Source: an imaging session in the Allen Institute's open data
# The visual cortex of a mouse that stopped working and grew drowsy

This mouse was supposed to spend an hour reporting changes in a stream of pictures. It reported five of the first 29, the last of them about six minutes in, and let the next 302 pass. It ran for a while and then settled. For sixteen minutes it sat almost motionless with its eye narrowed to a slit, while its pupil and its cortex cycled in a way that resembles light sleep. The pictures kept coming throughout.

The session therefore asks an unplanned question: what does visual cortex lose when its owner withdraws? It lost surprisingly little of the picture. In the drowsy spell, the recorded neurons still identified which of eight pictures was on the screen on 80% of flashes. What faded was amplification: the large, late responses seen during running, and with them much of the extra activity that marks a picture as different from the last one. Both were already weak when the mouse was merely sitting still.

## The circuit and the experiment

Signals from the eye pass through the thalamus to the primary visual cortex, V1, and on to neighbouring areas such as the lateromedial area, LM. Excitatory neurons carry the message within and between these areas. How strongly they answer depends on local inhibition and on arousal systems whose activity is mirrored in the size of the pupil.

The mouse was a 198-day-old male whose excitatory neurons made the calcium indicator GCaMP6f, which brightens when a cell fires. A two-photon microscope followed 343 cells about eleven times a second: 206 in V1 at a nominal depth of 175 µm ("upper V1"), 85 in V1 at 270 µm ("deeper V1") and 52 in LM at 270 µm. It also recorded the neuropil, the mesh of axons and dendrites between the cell bodies.

A picture appeared for 250 ms every 750 ms and repeated until another replaced it. After five free rewards at the start, licking after a change earned water. Occasionally a flash was left out. The eight pictures were very familiar, from 41 earlier sessions. Grey screen preceded and followed the task, and a 30-second film was shown ten times at the end.

Light from the screen leaked into the microscope, which made every cell appear to prefer some pictures. The leak gave the picture away on 34–41% of changes before any neuron could have responded. With the leak removed, that figure fell to 13%, which is chance. The cell measurements below have the leak removed. The leak also showed that the screen and microscope clocks stayed aligned all hour.

## The cortex slid into a sleep-like rhythm

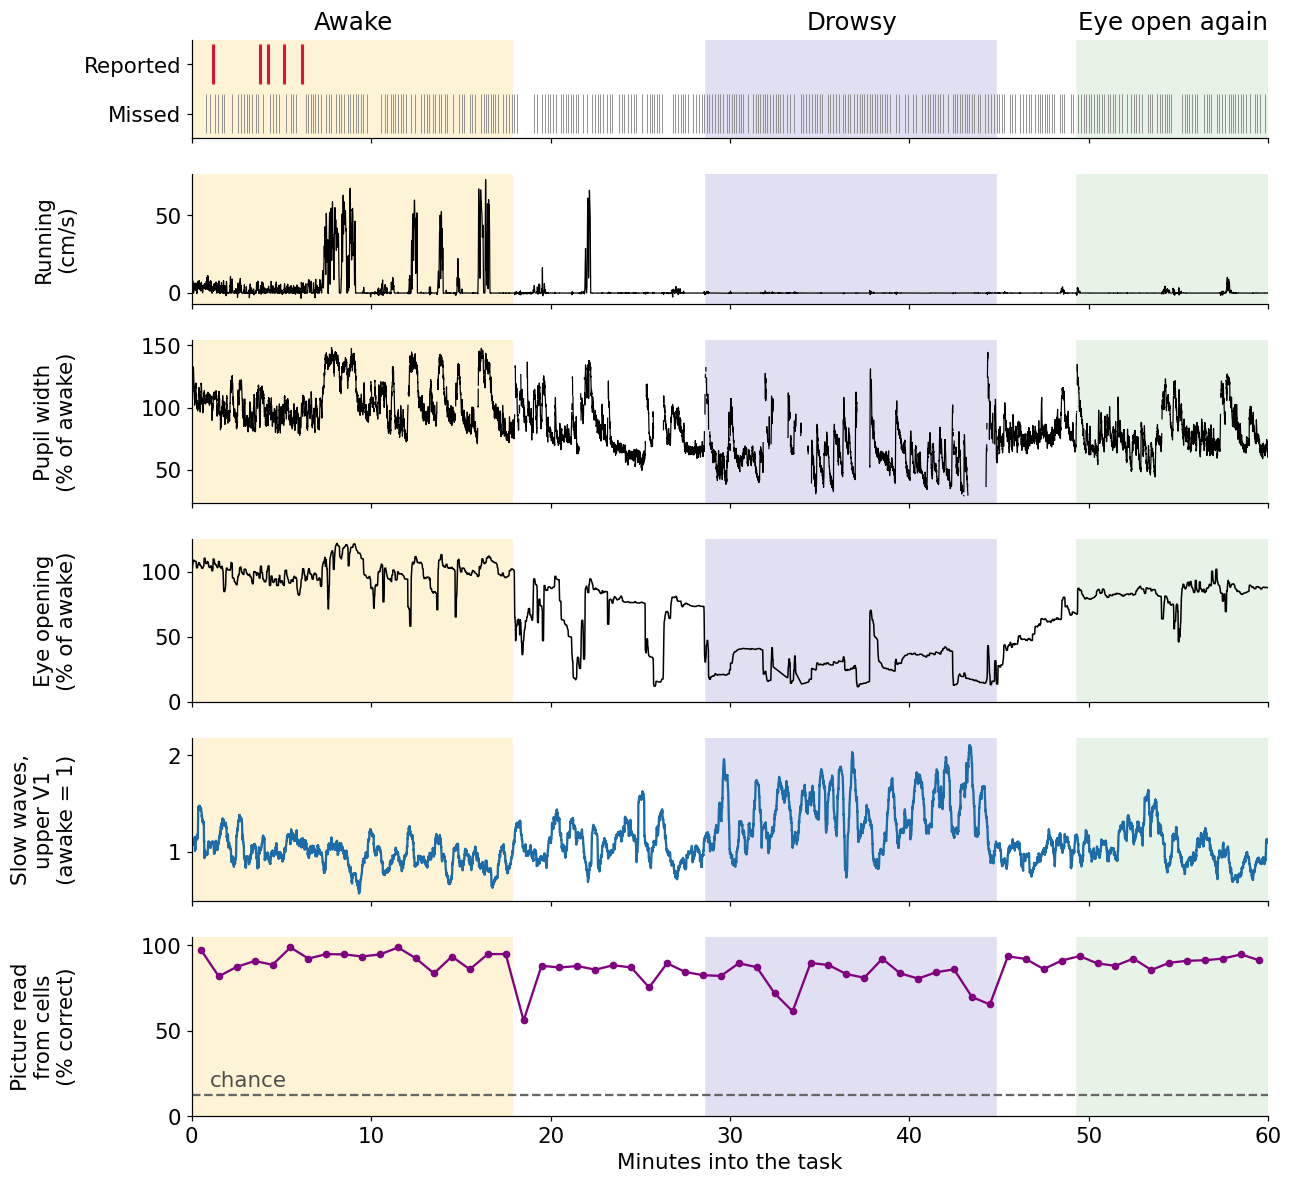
Three stretches of the hour stand out, with mixed periods between them. For the first 18 minutes the eye was wide open and the mouse often moved. From minute 29 to minute 45 the wheel was still 97% of the time, the pupil shrank to 60% of its waking width, and the visible eye shrank to 28% of its waking area. In the last 11 minutes the eye was open again, although the pupil regained only three quarters of its width and the mouse mostly stayed still. It licked in occasional bouts during the hour but never resumed work.

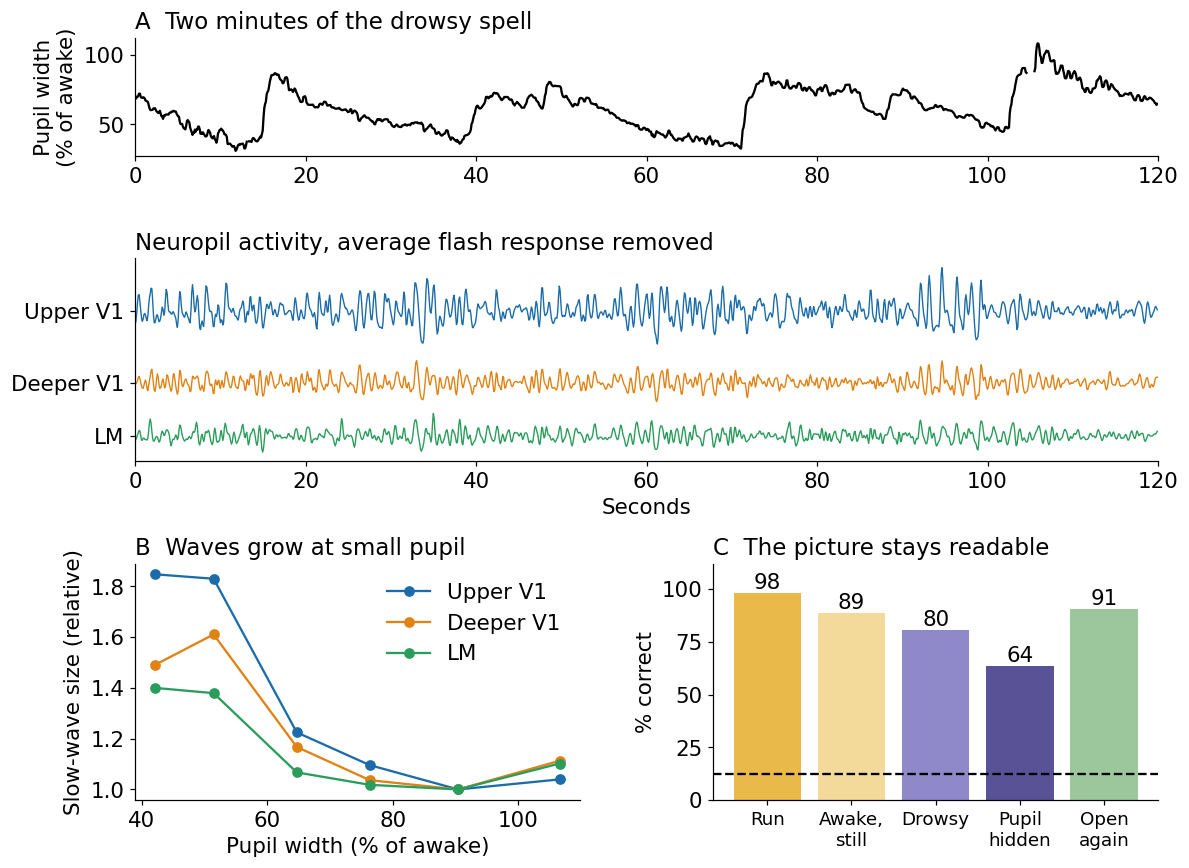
During the drowsy spell the pupil traced a sawtooth (panel A). It narrowed gradually, sprang from about 45% to about 80% of its waking width within three seconds, and narrowed again. There were 24 visible dilations, a median of 26 seconds apart; the lids hid the pupil for about a quarter of the spell.

As the pupil narrowed, the neuropil developed slow waves, meaning fluctuations at 0.3–2.5 cycles per second beyond the average response to each flash. When the pupil was below 57% of its waking width, these waves were 1.8 times their quiet waking size in upper V1, 1.6 times in deeper V1 and 1.4 times in LM (panel B). The two areas also moved more closely together, their correlation rising from 0.55 to 0.71. Brain movement was smaller at these times, so it is an unlikely source.

Within the spell, wave size in upper V1 ran opposite to pupil width, with a correlation of −0.50; shifting the two records in time never gave a value below −0.15. The waves there shrank after 13 of 16 well-tracked dilations, typically by 18%. Deeper V1 did not show that abrupt drop.

Other work shows that head-fixed mice often fall asleep, and can do so with open eyes (Turner and colleagues, 2020, PMC7758068). In mouse non-REM sleep, noradrenaline neurons and the pupil fluctuate slowly (reviewed in PMC9099715), and brief arousals recur on a cycle of about 50 seconds (PMC8291975). The likely reading is that this mouse repeatedly sank towards sleep and was pulled back by pulses of arousal. No brain or muscle electrical activity was recorded, so sleep itself is unproven.

## The picture stayed in the cortex

The pattern of activity across the cells identified the picture on 87% of single flashes, judged on runs of flashes that had not been used to learn the patterns. Chance is 12.5%. Accuracy was 98% during running, 89% during still wakefulness, 80% in the drowsy spell and 91% once the eye reopened (panel C above). The recovery argues against a recording that was simply deteriorating.

On the 302 consecutive changes that the mouse ignored, the cells named the new picture 87% of the time. Its failure to respond was therefore not for lack of visual evidence in V1 and LM.

Most of the drowsy loss went with the eyelid. While the pupil was visible, accuracy was 87%, nearly the still waking level. On 338 drowsy flashes when the lids were so narrow that the camera lost the pupil, it was 64%. Presumably a slit remained open. The worst minute of the hour, just after minute 18, came outside the drowsy spell, during a bout of licking with the eye partly closed.

Residual screen light does not explain the surviving signal. Activity taken only from the grey gaps between pictures still gave 69% in the drowsy spell, and 54% with the pupil hidden.

The slow waves did come with a cost. Among drowsy flashes with a visible pupil, accuracy fell from 91% when waves were smallest to 82% when they were largest. Yet the code remained recognisably the same: patterns learned only from the first 18 minutes identified 67% of drowsy flashes and 85% of flashes at the end of the hour.

The probable explanation is that the route from eye to thalamus to cortex stays open in this state, with internally generated activity added on top. Human auditory cortex similarly keeps selective responses during sleep (Hayat and colleagues, 2022, PMC9276533).

## Upper V1 marks the beginning and end of a picture, and the deeper cells respond later

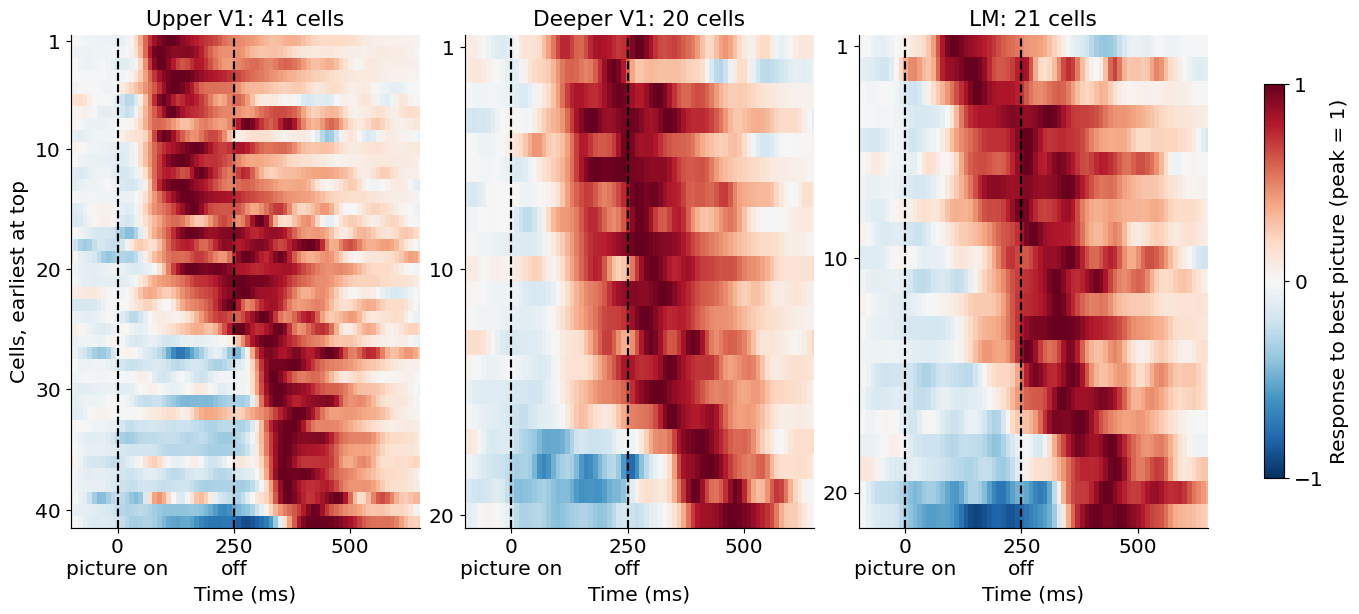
Eighty-two cells had a clear response to at least one picture, where chance would give about one. Each row above is one of them, and they fall into three rough groups. Twenty-four fast cells reached half their peak within about 100 ms of the picture appearing. Thirty-four slow cells built up during the picture and typically peaked after it had gone. Twenty-four offset cells rose only when it disappeared.

The groups were unevenly distributed. Upper V1 held 19 of the fast cells and 15 of the offset cells, whereas 27 of the slow cells lay in deeper V1 or LM. Among cells responding to the picture's arrival, the median time to half peak was 81 ms in upper V1, 135 ms in deeper V1 and 170 ms in LM. The lead of upper V1 was clear, but the difference between the two deeper fields was not reliable. Each cell kept its place in the order: timings from separate halves of the flashes differed by a median of 13 ms.

Upper V1 was strikingly symmetrical. Its fast cells reached half peak 73 ms after the picture appeared, and its offset cells did so 69 ms after the picture vanished. For a neuron that watches a small patch of the screen, the return to grey is a change in light like any other. One reading of the matching delays is that equally direct input from the thalamus drives both groups, although offset cells could also be rebounding from inhibition. The slow cells may depend more on activity accumulating within the cortex. Calcium signals in the deeper fields also rose more slowly on a grey screen, however, so part of the lag may belong to the cells themselves.

The direction of the difference is unexpected, because thalamic input arrives mainly in the middle of the cortex, and the shallowest field would not be expected to lead. That field contained small, densely packed cell bodies, while the deeper fields held sparser cells, some of them larger. One guess is that the fields lay in deeper layers than their nominal depths imply, with the upper one near the input layer. The session cannot establish layer identity.

## Running mattered more than drowsiness for the late responses

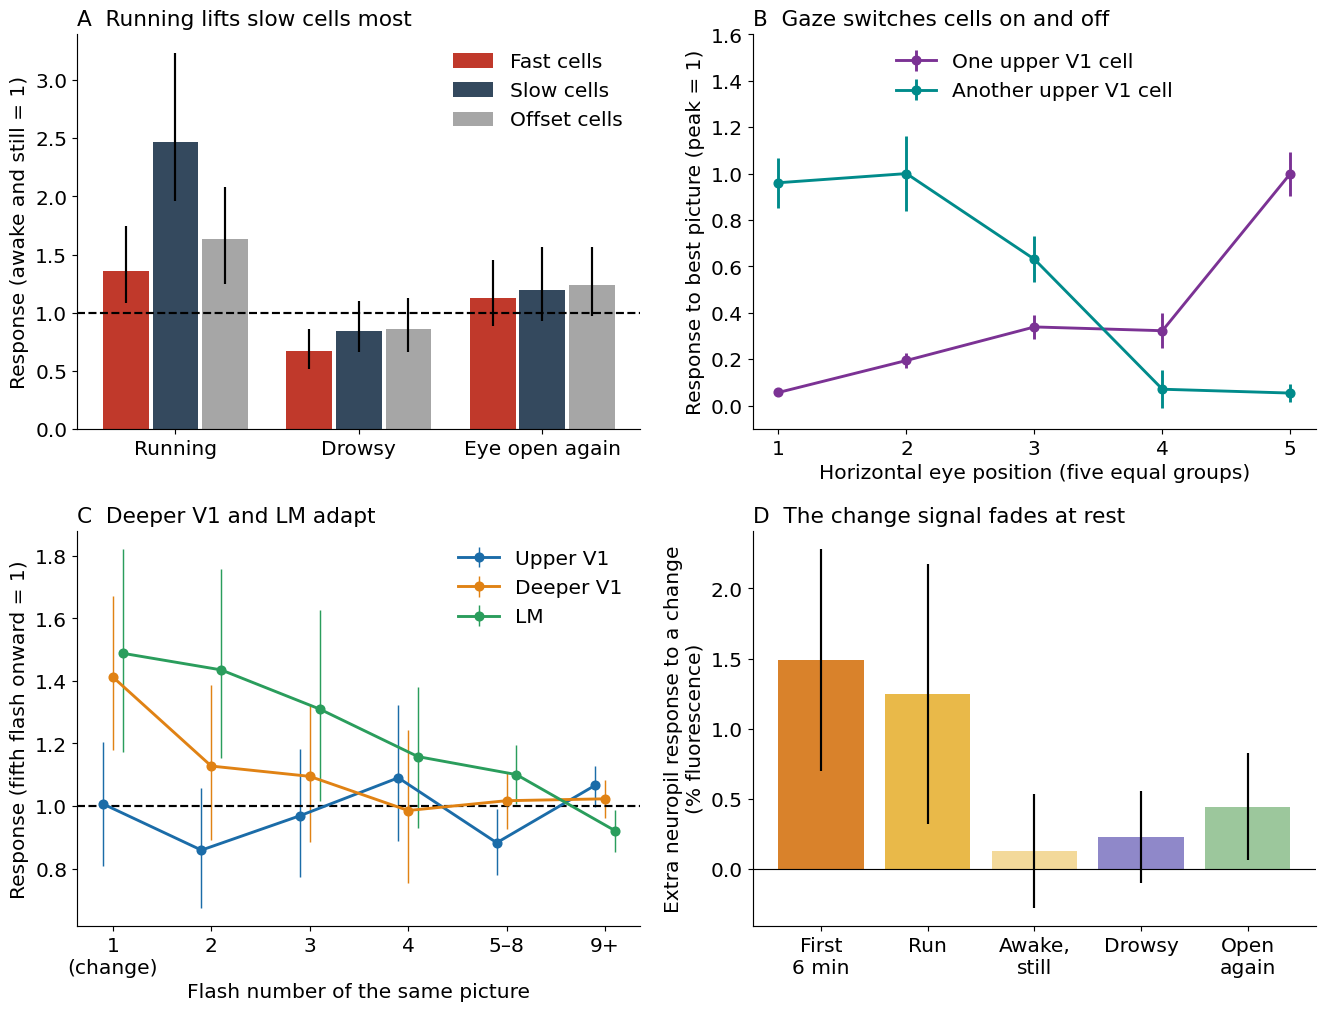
Compared with still wakefulness, running multiplied the responses of slow cells by 2.5, offset cells by 1.6 and fast cells by only 1.4 (panel A; error bars are 95% intervals for these particular cells, or standard errors in panel B). Twenty-nine of the 34 slow cells gained. The contrast held when the eye pointed in the same direction in both states. A wide pupil without running went with a gain of 1.4 in fast and slow cells alike, so the extra boost to slow cells was tied to locomotion, or to the stronger arousal that accompanies it.

Over the drowsy spell as a whole, neither slow nor offset cells lost a statistically clear amount; slow cells kept 84% of their still, awake response. The late responses had already fallen when the mouse stopped moving. Fast cells kept 67%, but their loss went mostly with the eyelid: they kept 88% while the pupil was visible and 43% when it was hidden. When the pupil was smallest and the waves largest, fast cells kept 85% and slow cells 68%, a difference too uncertain to say whether drowsiness spares early responses at the expense of late ones. By the end of the hour all three groups were at or slightly above their early still level, so there was no sign of cumulative fatigue.

Nor did the drowsy cortex fall silent. The average cell produced 1.3 large calcium transients a minute, against 0.9 in early still wakefulness and 2.3 during running. The rate stayed at 1.3 after the eye reopened, so the rise cannot be assigned to drowsiness alone.

Locomotion is known to strengthen V1 responses and to alter several classes of inhibitory neuron, in ways more complex than a simple release from inhibition (Pakan and colleagues, 2016, PMC5030095). A plausible mechanism for the pattern here is that running strengthens the cortex's own amplification. That would help most those cells whose responses take time to build. Because fast and slow cells mostly lay in different fields, response speed and location cannot be fully separated.

## Where the eye pointed switched cells on and off

Even with the mouse still and its eye open, 19 of the 82 responsive cells depended on horizontal eye position, where fewer than one would be expected by chance. The effect was independent of pupil size and time in the session. Eleven favoured one direction and eight the other. Among these selected cells, the response differed about sixfold between the two outer thirds of eye positions, or four- to fivefold on flashes not used to pick the cells. Panel B shows two V1 cells, about 50 µm apart, for which the same shift of gaze nearly silenced one and brought the other to life.

The simplest mechanism is optical. A cell watches a fixed patch of retina, and a turn of the eye slides a different part of the picture onto that patch.

This matters for interpreting drowsiness, because the eye, when it could be tracked, then rested towards one side. A cell's gaze preference with the eye open partly predicted whether it gained or lost in the drowsy spell, with correlations of 0.34 in upper V1 and 0.43 in the deeper fields. Some of the apparent effect of brain state therefore probably arose at the eye, through gaze and the drooping lid.

## The signal for change was strongest in the deeper fields and shrank at rest

A simple way to detect change is to respond less to whatever repeats. Cells in upper V1 that responded to picture onset did not do this on average. Their response to the first flash of a picture was 1.0 times their response to the fifth and later flashes (panel C). The ratio was 1.4 in deeper V1 and 1.5 in LM, after allowing for calcium left over from the previous flash. Deeper V1 lost most of its excess by the second flash, while LM appeared to decline over three or four flashes, although those curves rest on only 16 cells each.

The size of the extra response depended on what the mouse was doing. This was clearest in the neuropil of the two deeper fields, which pools many neurons (panel D). A change added 1.5% to its fluorescence in the first six minutes and 1.2% during later running, counting only changes with no licking nearby. It added 0.1% in still wakefulness, 0.2% in the drowsy spell and 0.4% at the end. The neuropil's response to an ordinary repeat was nearly the same in the drowsy spell as in the first six minutes, 0.43% against 0.46%. The neuropil of upper V1 carried a change signal less than half as large.

Part of the fading was a general loss of gain. Between minutes 6 and 28, when movement and stillness alternated, the change signal in the deeper neuropil was about four times larger during movement, but the response to repeats also more than doubled. The deeper cells themselves preferred a change by a similar factor, about 1.4, whether the waking mouse moved or sat still. Their ratio was 1.8 in the first 18 minutes and 1.1 in the drowsy spell, but that fall is statistically uncertain.

A strong change signal needed neither a lick nor a reward, since it appeared on some twenty changes while the mouse was running and ignoring the task. It went with an active animal. One guess is that changes recruit the same cortical amplification that running strengthens, and that this amplification tires with repetition.

There was little sign of a prediction of the picture. When a flash was omitted, only 8 of 343 cells reliably increased their activity, and the population did not reproduce the missing picture's pattern: allowing for leftover calcium, it was identified on 14% of omissions, about chance.

## A few cells were enough to name the picture

The clear responders made up 20% of upper V1, 24% of deeper V1 and 40% of LM, and 43 of the 82 responded clearly to just one picture. Weaker preferences were detectable more widely, in 44% of all cells. The 20 most informative cells identified the picture on 81% of flashes, close to the 87% achieved by all 343. Yet they were not indispensable. The other 323 still reached 71%, and even the cells without a clear response together named the picture on half of the flashes.

The film evoked repeatable activity in 68% of all cells, usually weakly, and it did so about as often in cells without a clear picture response (67%) as in those with one (71%). In a still mouse the film produced about 1.7 large transients per cell per minute, twice the 0.8 seen on a grey screen. Eight still pictures probably contain too few features to suit most of these selective cells, and long familiarity may have thinned the responses further.

Neighbours had little in common. In upper V1, similarity of film responses was unrelated to distance beyond 20 µm. This fits the known intermingling of differently tuned cells in mouse cortex. Apart from the signal they had in common with the surrounding neuropil, which was removed along with the leak, cells shared little moment-to-moment fluctuation: the correlation was 0.007 for cells 20–50 µm apart and 0.003 beyond 200 µm.

## What this session suggests

In this one mouse, the identity of a picture and the emphasis placed on it came apart. Identity was carried strongly by a few selective cells and weakly by many more. It survived disengagement, slow waves and, in part, a nearly closed eye. Emphasis, in the form of large late responses and extra activity after a change, belonged mainly to deeper V1 and LM and was strong while the animal was active. Neither was sufficient to make the mouse respond: during running both were at their height, and it still let the changes go by. The failure probably lay beyond these areas, in motivation or in the circuits that decide whether a picture is worth acting on.

